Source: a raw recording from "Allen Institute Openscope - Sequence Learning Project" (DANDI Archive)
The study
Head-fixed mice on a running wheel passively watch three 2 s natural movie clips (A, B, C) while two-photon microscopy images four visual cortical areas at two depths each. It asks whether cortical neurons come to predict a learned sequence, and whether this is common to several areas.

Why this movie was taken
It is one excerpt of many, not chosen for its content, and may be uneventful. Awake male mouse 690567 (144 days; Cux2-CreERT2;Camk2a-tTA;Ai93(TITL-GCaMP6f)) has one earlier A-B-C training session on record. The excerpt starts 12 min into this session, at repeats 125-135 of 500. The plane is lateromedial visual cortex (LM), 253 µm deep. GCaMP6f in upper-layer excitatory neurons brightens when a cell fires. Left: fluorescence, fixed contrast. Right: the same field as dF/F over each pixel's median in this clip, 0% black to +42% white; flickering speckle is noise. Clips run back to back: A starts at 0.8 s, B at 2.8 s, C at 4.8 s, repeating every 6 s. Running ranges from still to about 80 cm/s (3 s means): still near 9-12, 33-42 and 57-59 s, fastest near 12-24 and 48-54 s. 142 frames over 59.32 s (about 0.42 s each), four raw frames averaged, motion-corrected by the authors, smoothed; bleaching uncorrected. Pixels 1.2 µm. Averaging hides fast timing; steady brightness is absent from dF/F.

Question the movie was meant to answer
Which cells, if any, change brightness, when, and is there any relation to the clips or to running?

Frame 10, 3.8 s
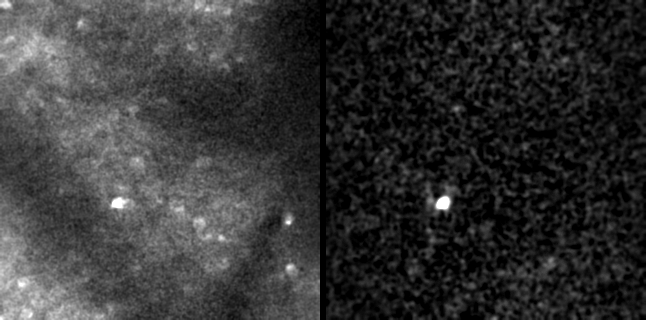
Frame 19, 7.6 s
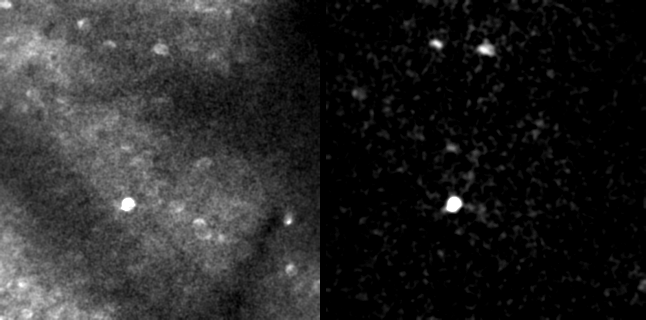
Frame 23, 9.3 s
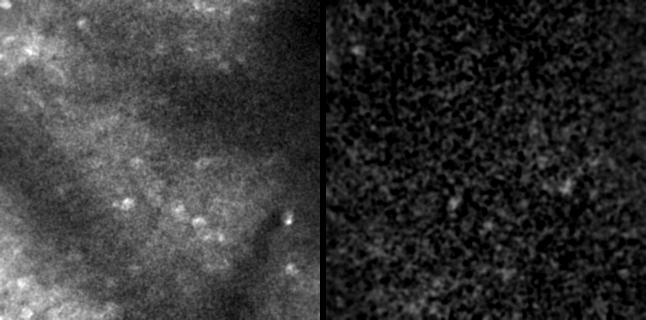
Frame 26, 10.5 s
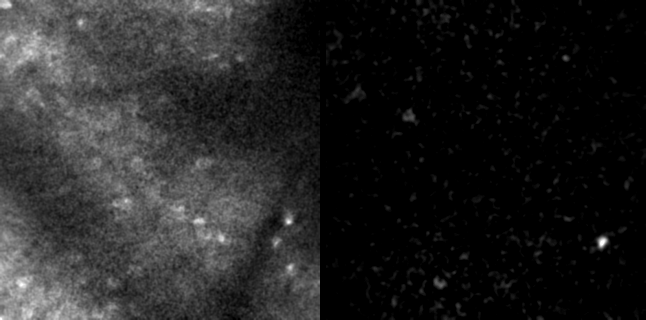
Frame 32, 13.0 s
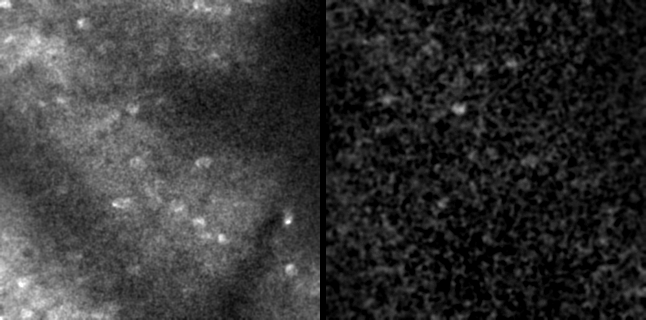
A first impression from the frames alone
One LM neuron fires in the first averaged frame after clip B starts in seven of ten presentations. Frames: the same small soma brightens near 2.9, 15.1, 21.0, 39.1, 45.0, 50.9 and 57.2 s. Each time it is the first 0.42 s frame after B starts, and the signal is almost gone one or two frames later. This happens while running and while still. The misses are the Bs starting at 8.8, 26.8 and 32.8 s, and two of these fall close to a change from running to stillness. One weaker event comes at the start of A (13.0 s). Inference: a short burst locked to the B transition. In two presentations the frame label is only about 0.1 s after onset, so the averaged data cannot separate a fast visual response from firing that begins slightly before B. That is the distinction the sequence study cares about.

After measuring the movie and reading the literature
Neuron fires at clip starts, mostly clip B
One cell in a mouse visual area brightened just after film clip B began on seven of ten showings, but the next day, in random order, its two strongest flashes followed starts of clip A, so it is best read as an ordinary, unreliable response to a new clip starting; whether it predicts clip B could not be tested here.

What could not be tested comes first: ten of 500 repeats are available, averaged to 0.42 s, without clip images, pupil or the label convention, so cause and anticipation stay open. What came out against the first reading: the B preference is not significant in the two other movies of this mouse (p = 0.34 and 0.12).

The observation holds. One small soma of 112 brightens after clip B in 7 of 10 presentations, by 27-66% dF/F, from a flat baseline, and is mostly gone one or two frames later. Clip A gave 2/10, clip C 0/10. The field did not move or brighten, the count survives all nine ROI and neuropil settings, and scrambled data allowing for the choice of cell and phase reached only 3-5 hits. Averaging four frames blurs timing but cannot create this: the cycle is 14.26 frames, so sampling does not lock to it. Two details need correction: there are two A-onset events, and a touching second soma causes the small C event.

The same cell can be found one day later in random order, by registration (r 0.92) and by its lit shape (r 0.93, against 0.19 for the neighbour). There its two strongest events follow starts of A, one after C and one after A, which the mouse could not have predicted. Hits were A 2/8, B 3/9, C 2/8 and grey 0/5, so it is unreliable. Three days before, the probable same cell fired at B 3/10 and A 1/10. At z > 4, all 17 events in three movies begin in the first 0.84 s of a clip, and the two movies not used to find the cell support clip-start locking (pooled p = 0.0003; a stricter first-frame test gave 0.085 and 0.007).

I therefore infer a variable response to clip starts, B-biased in this excerpt. Anticipation is unlikely but not excluded: the fitted burst falls before B only if labels mark the end of each average. Running does not account for the misses, since a hit follows the same kind of stop. A hint that B after A is favoured (3/4 vs 0/5) is weak and post hoc.

The nearest paper opened, PMC8397750, describes sparse, precise, stochastic movie episodes with unstable gain in V1; PMC10849505 reports more onset activity after sequence training. Clip-locked cells are ordinary here too: 9/10 in a V1 movie of another mouse. No source paper was found. What is left as new is one LM example.

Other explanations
1. Learned A-to-B transition or expectation signal (about 6%). For: B bias in the fixed sequence (7/10); random-order B after A 3/4 vs B after B, C or grey 0/5, one-sided p = 0.048, uncorrected and post hoc, weak events (z 4-5), the 0.84 s one beside a very bright neighbour. Against: largest random-order events are A onsets that could not be predicted. Decisive test (500 repeats and random block by predecessor) not possible here.
2. Firing before B (about 4%). A fixed-latency fit gives +0.28 to 0.34 s for start labels, +0.08 to 0.14 s for centre, -0.08 to -0.14 s for end labels. The record does not state which; end labels are unlikely since the first frame is labelled 0.0 s. One next-day frame (fr 55, z 3.8) is labelled 0.08 s before B; under start labels most of it falls after onset.
3. B-specific visual content (about 9%). Fits the main movie; the next-day A events need tuning drift or a false match, and the footprint match (r 0.93) makes the latter unlikely.
4. Running state explains the misses: not supported. Hits at 3 s mean speeds 0-75 cm/s; misses at 8.8 and 32.8 s follow a stop, but so does the hit at 56.8 s. Three misses are too few to exclude a modest effect.
5. Motion, light leak, averaging or chance (about 1%). Averaging four frames only smears timing by up to 0.42 s; the cycle is 14.26 frames, so no frame-rate aliasing. Choosing the best cell is covered by the family-wise null; excerpting limits how far 7/10 generalises.

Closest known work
NEAREST, PMC8397750 (opened, passages): V1 L2/3 cells respond to repeated natural movie clips with sparse, temporally precise, stochastic episodes, stable in time, unstable in gain across weeks. Same: brief precise episode, misses, day-to-day change. Differs: V1, GCaMP6s, no learned order. Left as new: only one LM example at a clip start in an A-B-C sequence.
PMC10849505 (opened, passages): V1 L2/3, trained grating sequence ABCD; after training more cells are active at or near element onset or just before the next transition. Same: fixed sequence, onset activity. Differs: gratings, V1, population result.
PMC10619982 (opened, passages): movie-fields down to 0.02 s in nearly all V1 and AM-PM units; selectivity kept when immobile and with scrambled frames. Differs: electrophysiology, one longer movie, LM not named in the passages read.
PMC8397766 (abstract only, not opened): drift of V1 movie responses across sessions.

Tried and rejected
Motion, light step, duplicate frames. Chance after choosing the best cell. ROI or neuropil choice. Frame-rate aliasing. Bleed from the abutting soma: explains only the small C event. Running as cause of the misses (a hit follows the same kind of stop). Latency fit to settle anticipation: depends on the unstated label convention. Field-wide onset response: active fraction 3.2% at clip start vs 2.0-2.7% later in the main movie, flat next day, so the cell does not follow a field-wide event. One script returned nothing and was rerun as 33 and 34.

